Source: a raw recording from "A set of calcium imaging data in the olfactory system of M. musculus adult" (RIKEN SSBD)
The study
Two-photon calcium imaging in living adult mice, from sensory neurons in the nose to mitral/tufted (M/T) cells in the olfactory bulb, comparing activity during nasal airflow and during odors at several dilutions.

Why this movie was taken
It is one recording of many, apparently an odor trial (the "_2" may be a trial number). The mouse is tracheotomized, with artificial sniffing, one cycle per 0.6 s (inferred). GCaMP3 reports calcium in M/T cells (dendrites in glomeruli, inferred). Odor: beta-citronellol, 1:100 (from the file name). Stimulus times are not recorded; onset near 55 s is inferred from other sampled trials of the series, and the end is unknown. Both panels show the same 509 x 509 µm field, 1.99 µm per pixel. Left: fluorescence (gray). Right: dF/F against the mean of 48-53 s: black no change, red +30%, yellow +80%, white +150% or more, blue -25%, cyan -50%. 88 frames, 0.429 s apart, cover 39.9-77.3 s of an 81 s recording. Limits: 3-frame running mean, spatial blur, no motion or bleaching correction, detector offset not subtracted; sniffs are not resolved, and fast flicker or banding may be aliasing.

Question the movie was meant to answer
Does M/T cell calcium signal change around the inferred odor time, and if so where, in which direction and for how long?

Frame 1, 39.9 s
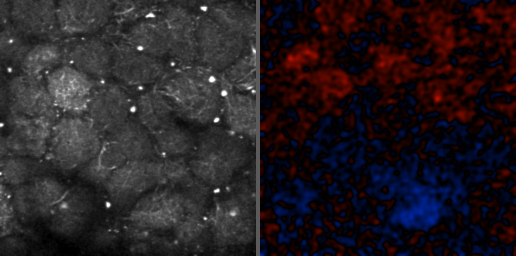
The rounded compartments tiling this field are most likely glomeruli of the olfactory bulb, roughly 70 to 110 µm across, where axons of sensory neurons sharing one odorant receptor contact the apical dendrites of a dedicated set of mitral/tufted (M/T) cells. The GCaMP3 signal fills each compartment diffusely, and fine bright strands in several are probably dendritic branches. The compact bright spots could be cell bodies or autofluorescent deposits; this frame cannot distinguish them.

From other work, receptor activation releases glutamate onto M/T dendrites, and calcium enters as they depolarize, while periglomerular and other inhibitory interneurons restrain them. Airflow alone can drive this circuit, because sensory neurons also respond to mechanical stimulation, to a degree that differs between glomeruli [PMC13116878]. The experiment asks how beta-citronellol changes calcium on top of that sniff-driven activity.

The system is now in its pre-odor state, but it is not uniform. Relative to the 48-53 s reference, one large, strand-rich glomerulus has lower calcium, by about 10%, while glomeruli across the opposite half of the field are a few percent higher and one small one is up by about 13%. The glomerulus-shaped deficit suggests spontaneous or airflow-driven fluctuation; the broader gradient could equally be slow drift in focus or brightness. Any odor response must therefore stand out from a moving baseline.

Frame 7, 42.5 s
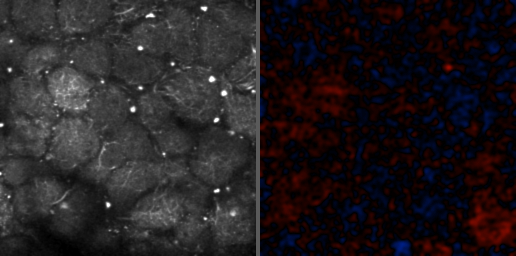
The M/T cells are still in their pre-odor state, and the early imbalance between glomeruli has mostly disappeared. The strand-rich glomerulus that began about 10% below reference regains its signal within roughly a second, a rate blurred by the running mean, and then stays near baseline. Its dendritic strands also look slightly crisper, and the field-wide gradient fades over the same second. A small shift in focus or position could therefore explain part of both changes, which makes my earlier reading of spontaneous or airflow-driven activity less secure.

Smaller, glomerulus-sized differences remain and do not move together. The brightest glomerulus stays modestly elevated until about 42 s, then falls back, its small neighbor dips from above to slightly below reference, and one at the opposite corner of the field rises late. From other work, M/T cells sharing a glomerulus are coupled and receive common input, so independent fluctuations are plausible, though local motion remains possible. These swings, of roughly 10% at most, set the baseline variability for judging odor responses.

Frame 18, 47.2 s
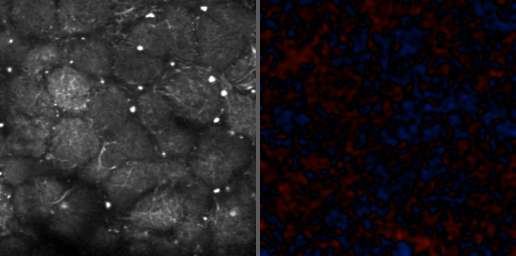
M/T cells are still in the pre-odor state, and calcium in individual glomeruli waxes and wanes without settling at a new level. The brightest glomerulus is modestly above reference near 43 s, falls almost to it around 44 s, rises again at 45-46 s, then fades, so the fall in my last note was not lasting. The corner glomerulus also weakens, partly recovers by 45.5 s and fades again. A glomerulus in the upper middle of the field rises only from about 44 s, while central ones dip briefly.

These different time courses, with dendritic strands staying similarly sharp, favor local activity over a field-wide focus shift, though small local motion remains possible. Airflow-driven input, probably shaped by local inhibition, could produce them. However, a 0.6 s sniff rhythm sampled every 0.429 s would alias to a cycle of roughly 1.5 s, so the apparent pace may not be real. By 47.2 s most glomeruli are near reference.

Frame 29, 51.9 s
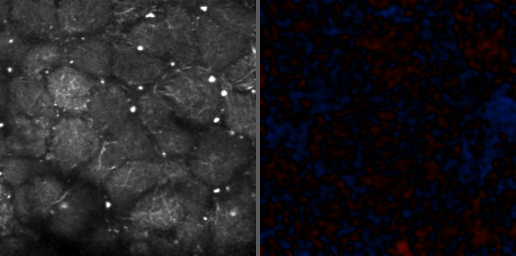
M/T cells remain in the pre-odor state, with weak, brief calcium fluctuations passing between glomeruli and no sustained response. Near 48 s, the large strand-rich glomerulus beside the edge of the field is slightly low while the brightest glomerulus and its small neighbor are slightly high; these differences largely fade by about 49.5 s. The edge glomerulus is then modestly raised at 49.4 s but below reference by 51.9 s, and a small glomerulus next to the strand-rich one is weakly elevated around 50-51 s.

Because these changes follow individual glomeruli and differ in sign, while the dendritic strands stay sharp, fluctuating airflow-driven input, probably shaped by local inhibition, remains plausible. Noise, small motion and aliased sniffing could still contribute. The apparent quiet does not show that activity has settled: from 48 s onward these frames help define the reference, so their average is near zero by construction.

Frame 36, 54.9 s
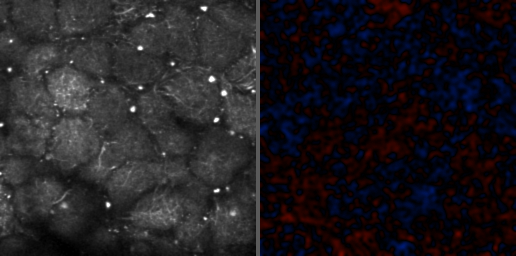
M/T cells still show only brief, weak, glomerulus-specific calcium fluctuations, with no sustained response by 54.9 s. The strand-rich glomerulus near the lower margin of the field rises by about 4% at 52.8 s and is slightly below reference by 53.7 s. A dimmer neighboring glomerulus, with faint strands radiating from its center, is raised by 53.7 s, peaks around 54.1-54.5 s at only about 5-6% above reference, and has largely faded by 54.9 s. A corner glomerulus follows nearly the same course and reaches about 9%, while part of the other large strand-rich glomerulus stays weakly low.

The rise fills one glomerulus while adjacent ones stay flat or dip, which suggests shared input to its M/T dendrites, probably airflow-driven, more than a focus shift. Inhibition could explain the weak decreases, but noise and aliased sniffing could too. These transients start over a second before the inferred odor onset, do not persist and are no larger than earlier swings, so they are best treated as baseline, although that onset is not recorded.

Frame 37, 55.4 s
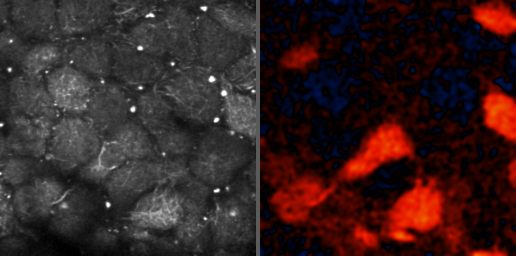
M/T cells in a subset of glomeruli now show an abrupt calcium rise, the first change well beyond baseline flicker. Within one frame step, the strand-rich glomerulus near the lower margin, a central glomerulus with its bright adjoining process, one at the side edge and one in an upper corner reach roughly 30-35% above reference. A glomerulus to the lower left and the brightest glomerulus's small neighbor rise less, by about 15-20%. The running mean blurs the onset and probably understates the rise.

The timing fits the inferred odor onset, so beta-citronellol has probably activated sensory neurons carrying particular receptors, whose glutamate depolarizes M/T dendrites. Responses fill individual compartments and their strands while adjacent glomeruli stay near reference, which argues against focus shift.

The brightest glomerulus and the other large strand-rich one are low by only 2-3%. Lateral inhibition could contribute, but the latter was already low at 54.9 s and both dips remain within baseline range.

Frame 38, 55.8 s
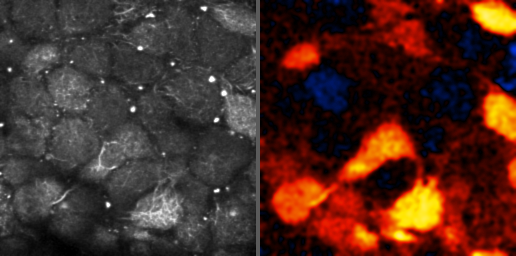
M/T cells in the responding glomeruli are still gaining calcium, and more glomeruli have joined. The strand-rich glomerulus near the lower margin reaches roughly 80% above reference, with its dendritic strands visibly brighter; the upper-corner one is already slightly higher, the side-edge one reaches about 65% and the central one about 55%. Continued receptor-driven glutamate release probably contributes, although the running mean and slow GCaMP3 kinetics would also stretch a sudden onset over several frames, and this second step is not much larger or smaller than the first.

The lower-left glomerulus climbs to about 45%, and its bright process, probably a dendrite, stays above the surrounding signal. A strand-bearing area near the upper margin and dim tissue beside the lower strand-rich glomerulus rise more weakly. These may be later or simply smaller responses; out-of-focus light could add to the latter.

Calcium in the brightest glomerulus is now about 7% low across its whole compartment while its small neighbor rises, and an edge glomerulus starts to fall. Odor-recruited inhibition could do this, as could reduced airflow-driven input, but dips this small must outlast baseline swings before they count.

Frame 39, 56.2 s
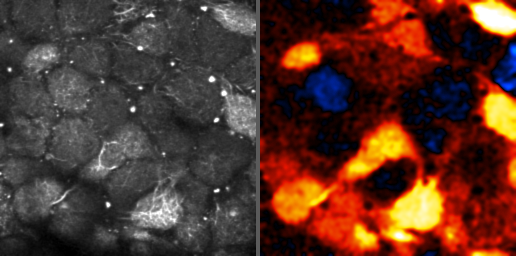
M/T cells in the responding glomeruli are still accumulating calcium, but to increasingly different levels. The upper-corner glomerulus pulls ahead to 150% or more above reference, the ceiling of the dF/F display. The strand-rich one near the lower margin reaches about 110% and the side-edge one about 95%, each gaining some 30% in this step. The central and lower-left glomeruli climb more gradually. A small compartment below the strand-rich glomerulus also passes 100%. These differences probably reflect how strongly each glomerulus's receptor is driven, plus local inhibition, although GCaMP3 is nonlinear and baseline brightness affects dF/F.

Calcium also stays about 10% low across the brightest glomerulus. It falls further, to about 17% below reference overall and 25% at its core, in an edge glomerulus lying between the upper-corner and side-edge responders. A central-right glomerulus is weakly low. Scattered light from active neighbors would mask such dips, not create them. M/T cells there probably lose ongoing airflow-driven activity, through odor-recruited interneurons or weaker sensory input; this movie cannot separate the two. In other work, suppressed M/T calcium was nearly always accompanied by reduced glutamate input [PMC8059884], so weaker input is a serious candidate.

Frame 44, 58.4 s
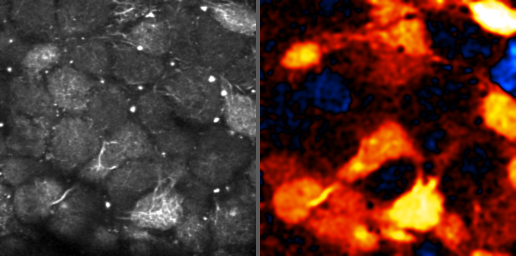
M/T cells have passed from the fast rise into a sustained response. The strand-rich glomerulus near the lower margin holds about 110% from 56.2 to 57.5 s, then eases to about 100%. The upper-corner one peaks around 56.7 s at roughly 180%, judged from the fluorescence because the dF/F display stops at 150%, and is already down to about 155%. Calcium held this high for over 2 s probably needs continued sensory input, because GCaMP3 decay alone should have lowered it further.

Glomeruli now diverge in time. The side-edge one drops from about 97% to 70%, the central one to about 50%, and the small compartment below the strand-rich one falls fastest, from over 100% to about 70%, while the strand-bearing area near the upper margin keeps climbing. Receptor adaptation and growing inhibition onto sensory terminals or dendrites could explain the declines; the slow climb may reflect weaker drive. Bleaching or focus drift fits such opposite trends poorly. The process beside the lower-left glomerulus stays bright as that glomerulus weakens.

Suppression diverges too. It deepens in the edge glomerulus to about 25% below reference, just over 30% at its core, eases to about 6% in the glomerulus I called brightest, and largely fades in the central-right one. Only the edge glomerulus is clearly beyond baseline swings.

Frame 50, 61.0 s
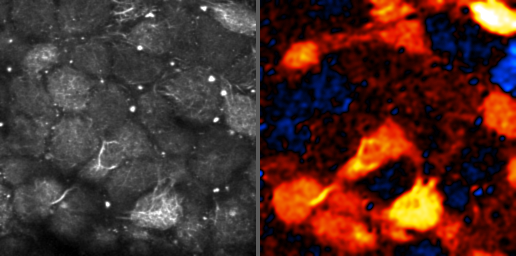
M/T cells are still in the sustained phase, but the odor response is narrowing to its strongest glomeruli. The upper-corner glomerulus declines to roughly 135% above reference but remains the strongest, and the strand-rich one near the lower margin eases from about 100% to 87%. Calcium falls further in the side-edge glomerulus, to about 45%, in the small compartment below the strand-rich one, to about 40%, and now also in the strand-bearing area near the upper margin, whose climb has ended. A weak response beneath that area disappears by about 60.5 s. Weaker drive with receptor adaptation, probably plus presynaptic inhibition, could explain this uneven loss; a sudden odor end fits poorly with the persistent responders.

The central glomerulus holds near 45-50%, while its branched process, probably an M/T dendrite, rises to about 65% and stands out increasingly from it. That may be one cell's continued firing, but the field also begins to shift by roughly 1 µm, which affects thin processes most.

The edge glomerulus stays about 22% below reference. Suppression weakens in the one I called brightest, but decreases of a few percent appear in neighboring tissue and beside the upper-corner responder. Broader inhibition is plausible; at this depth, the same slow shift is too.

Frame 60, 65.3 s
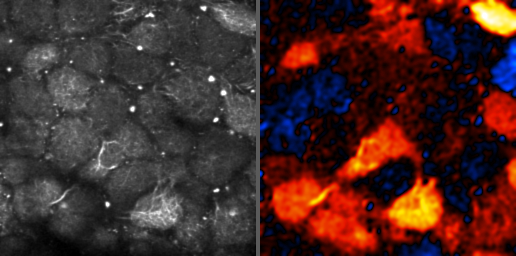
M/T cells are still responding about 10 s after the inferred odor onset, but their calcium is now subsiding slowly. The strand-rich glomerulus near the lower margin eases from about 87% to roughly 67% above reference, the upper-corner one from about 135% to 110%, the side-edge one to about 26%, and the brightest glomerulus's small neighbor to about 37%. The strand-bearing upper area and the band linking it to that neighbor fade further. The central and lower-left glomeruli weaken least, holding near 40%.

Such a gradual decline over 4 s is slower than expected if input had stopped and GCaMP3 were simply decaying. Sensory adaptation, presynaptic inhibition or falling odor concentration could explain it. Bleaching alone fits poorly, since non-responders show no comparable drop.

The processes beside the central and lower-left glomeruli still exceed their surroundings, though the central one less brightly than before. Suppression in the edge glomerulus holds near 22%. The brightest glomerulus stays only about 5% low, compatible with weak inhibition or slow drift.

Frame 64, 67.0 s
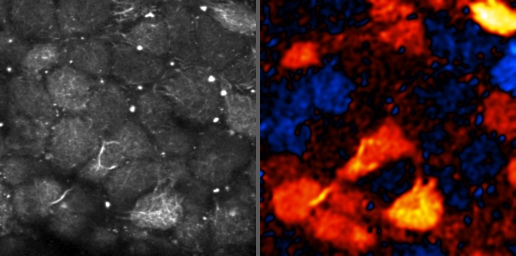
M/T cells in the responding glomeruli are still held active about 12 s after the inferred odor onset, and their decline remains slow. Calcium in the strand-rich glomerulus near the lower margin wobbles between about 60% and 70% above reference, and the upper-corner one, near 105%, remains the strongest. The central and lower-left glomeruli and their bright processes roughly hold, while the side-edge one eases to about 20%. Without continued drive, GCaMP3 signal should have fallen clearly within 1.7 s, so sensory input probably persists at a partly adapted level.

Among non-responders, calcium slips slightly lower. The glomerulus I called brightest falls from about 5% to 11% below reference by 67.0 s, while the central-right and the other large strand-rich ones are only a few percent low. The edge glomerulus stays near 22% down. Sustained interneuron inhibition could explain this, but the faint, widespread shift also fits slow bleaching or drift; only the edge glomerulus's suppression is clearly beyond that.

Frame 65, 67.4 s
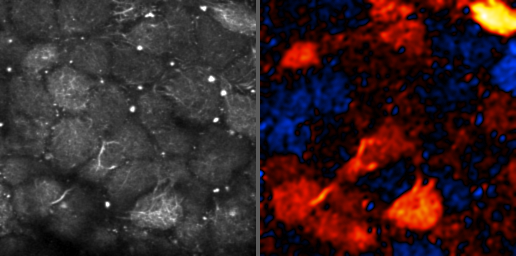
M/T cells across several responding glomeruli now lose calcium together, ending the slow decline. In one frame step the strand-rich glomerulus near the lower margin drops from about 62% to 40% above reference. The central glomerulus roughly halves to near 20%, the side-edge one falls to about 9%, and the lower-left one loses about a third. The brightest glomerulus's small neighbor and the upper-corner one barely decline yet.

This shared drop is much faster than the earlier uneven decline, so sensory drive has probably fallen abruptly. Odor offset about 12 s after onset is a good candidate, though aliased sniffing could mimic a single step. The branched process beside the central glomerulus dims too but stands out again, perhaps because its calcium started higher or clears more slowly.

The edge glomerulus eases from about 22% to 18% below reference in the same step, the first change in several seconds, and the one I called brightest from about 11% to 7%. Both argue against uniform dimming and would fit waning inhibition or returning input, although the second is within baseline range.

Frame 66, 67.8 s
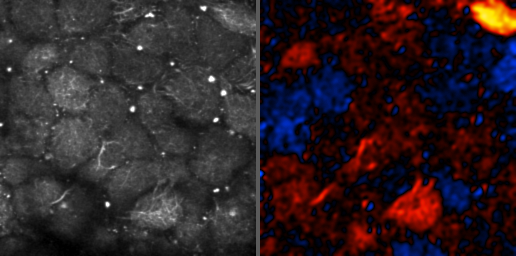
M/T cells in the responding glomeruli keep losing calcium for a second consecutive frame, as expected if sensory input has largely stopped. The strand-rich glomerulus near the lower margin falls from about 40% to 22% above reference. The lower-left one drops to roughly 10%, while the central and side-edge glomeruli come close to reference. This continuation strengthens the case for odor offset over an aliased single step, although the running mean would itself spread one sudden drop over several frames. The visible decay combines falling calcium with slow GCaMP3 kinetics.

The upper-corner glomerulus now falls too, from about 100% to 70%, a step later than the others, perhaps because its receptor is sensitive enough to respond to residual odor. The processes beside the central and lower-left glomeruli dim but outlast the diffuse signal around them.

Suppression starts to reverse in step: the edge glomerulus rises again, to about 15% below reference, as its excited neighbors lose drive. The one I called brightest does not follow and stays about 8% low, which slow drift could explain.

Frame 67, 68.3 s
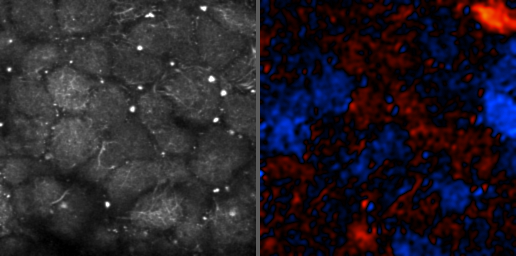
M/T cells have now lost most of the odor response, and one responding glomerulus overshoots into suppression. The side-edge glomerulus, near reference one frame ago, falls to roughly 20-25% below it across its whole compartment. GCaMP3 decay alone would only return it to baseline, so its airflow-driven activity has probably dropped too. Inhibition outlasting the excitation, adapted sensory neurons or M/T afterhyperpolarization could each do this. One frame cannot show whether the undershoot lasts.

Calcium in the strand-rich glomerulus near the lower margin falls to within a few percent of reference, the remainder mostly along its dendritic strands. The upper-corner response roughly halves to about 33%. The central glomerulus slips slightly below reference and its branched process no longer stands out. A third frame of shared decline makes odor offset near 67 s the best explanation.

The long-suppressed edge glomerulus continues the recovery that began with the first drop and is now about 11% below reference, while its neighbor undershoots. Since nearby compartments move in opposite directions, uniform drift or bleaching fits poorly.

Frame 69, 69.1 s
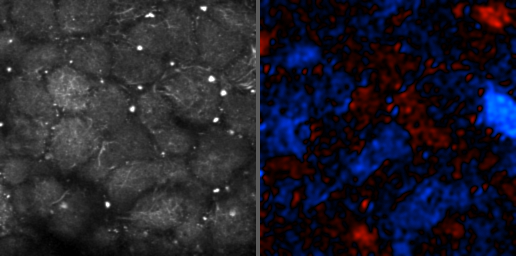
M/T cells in the odor-excited glomeruli now pass beyond decay into a post-odor undershoot, which answers the question left by one frame. The side-edge glomerulus stays low and deepens to roughly 30% below reference. The strand-rich one near the lower margin crosses below reference by 68.7 s and reaches about 10% down, joined by the central glomerulus and the brightest glomerulus's small neighbor. The upper-corner one, the strongest responder, is still falling, to about 15% above reference.

Meanwhile, the long-suppressed edge glomerulus returns to within about 5% of reference. This near-mirror reversal suggests that odor-recruited inhibition is lifting or input is returning there, while formerly driven glomeruli lose airflow-driven activity. Adapted sensory neurons, glomerulus-specific lingering inhibition or M/T afterhyperpolarization could cause that loss; calcium alone cannot separate them. Drift could contribute to the shallow dips, but not plausibly to the deep side-edge undershoot beside a recovering neighbor.

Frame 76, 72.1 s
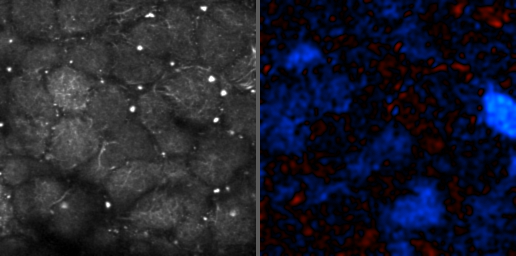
The odor-excited glomeruli are now in a sustained post-odor undershoot. M/T calcium in the side-edge glomerulus stays roughly 30% below reference, so its undershoot has lasted nearly 4 s, while the strand-rich one near the lower margin deepens from about 10% to 15% down. The brightest glomerulus's small neighbor also stays about 17% low, but the central one barely begins to recover. GCaMP3 decay cannot hold signal below baseline, so airflow-driven activity there is probably still reduced.

The undershoot does not scale with response size. The upper-corner glomerulus, the strongest and most persistent responder, has returned to within about 5% of reference without passing below it, whereas the side-edge one, which weakened markedly during the odor, undershoots most. Sensory adaptation or glomerulus-specific inhibition built up during the odor would fit this better than afterhyperpolarization alone. Adaptation during the odor is not a full predictor either: the small compartment below the strand-rich glomerulus weakened even more, yet is only 5-10% low.

An upper-middle glomerulus rises modestly near 71 s and fades by 72.1 s, probably renewed baseline fluctuation. Shallow, widespread dips could include bleaching or drift.

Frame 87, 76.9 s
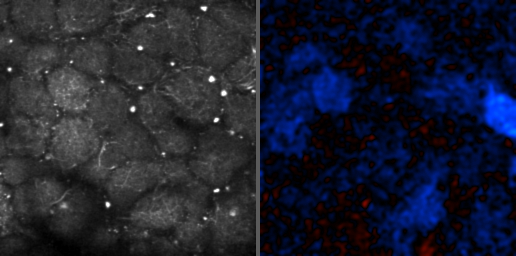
The M/T cells are slowly recovering from the odor, at different rates in different glomeruli. Calcium in the strand-rich glomerulus near the lower margin fluctuates between about 10% and 15% below reference and has gained little, while the brightest glomerulus's small neighbor recovers from about 17% to 10% low. The upper-corner glomerulus reaches reference by about 73 s with no clear undershoot. The side-edge glomerulus recovers only slightly, from about 30% to 25% down, more than 8 s after its undershoot began. That duration is hard to explain by M/T afterhyperpolarization alone; adapted sensory neurons or lasting glomerulus-specific inhibition are likelier. In another study, glomerular responses stayed reduced for minutes after a 30 s odor, attributed to sensory neurons [PMC4585128].

The brightest glomerulus sinks again to about 12% below reference by 76.0-76.9 s, although the odor has probably been off for some 9 s. Its dips therefore need not be odor-recruited inhibition; fluctuating airflow-driven activity or drift could explain them. A small glomerulus right of center is weakly raised around 73-74.3 s, then fades, within baseline range. The large strand-rich one's shallow dip from 73.9 s is similarly ambiguous.

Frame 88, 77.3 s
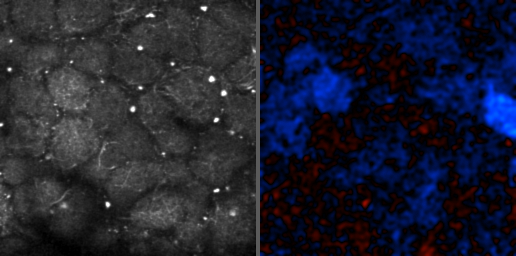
M/T cells in the strand-rich glomerulus near the lower margin may continue to regain calcium, moving from about 12% to 7% below reference. This single step is no larger than the preceding scatter, but it is in the direction expected if airflow-driven activity is returning. The side-edge glomerulus does not follow. It remains about 25% down, some 9 s after its undershoot began, so its full recovery time lies beyond this movie. Slowly recovering sensory neurons or lasting local inhibition remain the best guesses, and calcium in M/T cells alone cannot separate them.

The brightest glomerulus is about 15% low and the once-suppressed edge glomerulus dips to about 10% below reference, while the large glomerulus next to the brightest one stays within 1% of reference. Such glomerulus-specific differences argue against uniform bleaching, though not against local drift or fluctuating input.

Overall, the odor probably excited selected glomeruli for about 12 s, accompanied by clear suppression in one edge glomerulus, and left an aftereffect that differs between glomeruli. One trial cannot show how reproducible this is.

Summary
In the olfactory bulb, sensory axons sharing one receptor converge on a glomerulus and release glutamate onto the dendrites of its M/T cells, while interneurons restrain both; this wiring is known from other work. GCaMP3 here reports calcium in what are probably those dendrites.

From 39.9 to 54.9 s, individual glomeruli fluctuated by roughly 10% or less, including a strand-rich glomerulus that began about 10% low. At 55.4 s several glomeruli rose abruptly, reaching 100% or more above reference in the strongest by 56.2 s. The responses then diverged: the upper-corner glomerulus declined from roughly 180% to 105% by 67.0 s, the side-edge one from about 97% to 20%, and an edge glomerulus between them fell to about 25% below reference, just over 30% at its core.

Calcium dropped together across responders from 67.4 s, probably at odor offset. By 69.1 s some had passed below reference. The lower strand-rich glomerulus was still about 7-12% low at the end, whereas the side-edge one remained about 25% low.

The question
M/T calcium clearly changes around the inferred odor time. It rises in selected glomeruli at 55.4 s, including the lower strand-rich, central, side-edge and upper-corner ones. Most stay elevated until about 67 s, and the upper-corner one reaches within about 5% of reference by about 70 s. One edge glomerulus is suppressed from about 56 to 68.5 s. The side-edge glomerulus then undershoots from 68.3 s beyond the end. Shallower decreases elsewhere are mostly near baseline range or could reflect drift.

The movie answers where, direction and duration clearly for the large responses, but only partly for attribution to the odor, because stimulus times are unrecorded. Two further trials of this odor in the same field repeat the responders, the edge suppression and the side-edge undershoot, with the drop again 12 s after the rise. This makes a fixed stimulus of about 12 s very likely, though no blank trial was compared. Frames at 55.4, 61.0, 68.3 and 77.3 s show it best.

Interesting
1. The post-odor undershoot does not follow response size. The side-edge glomerulus stays 25-30% low for 9 s, while the stronger upper-corner one shows no clear undershoot, and both further trials agree. Adapted sensory neurons or lasting local inhibition could explain this. I am confident of the difference, but not its cause. Imaging sensory terminals and M/T dendrites together, with airflow on and off, would test it.

2. Suppression in the edge glomerulus begins with the odor response and starts to lift at 67.4 s, as its excited neighbors lose drive; in the two further trials it even passes slightly above reference. Inhibition between glomeruli could do this, but reduced sensory input is at least as likely: in other work, suppressed M/T calcium nearly always came with a reduced glutamate signal [PMC8059884]. I am confident of the timing, not the mechanism. A dilution series and local GABA-receptor block, with sensory input imaged, could separate these.

3. The branched process beside the central glomerulus stands out increasingly by 61.0 s, although the glomerulus's diffuse signal has plateaued. The further trials show the same, which makes chance unlikely, and one M/T cell may fire more persistently than its sister cells. I am least sure here, because the field shifts by about 1 µm during the odor in all three trials and thin processes are sensitive to motion. Sparse labeling with motion-corrected, faster imaging would test it.

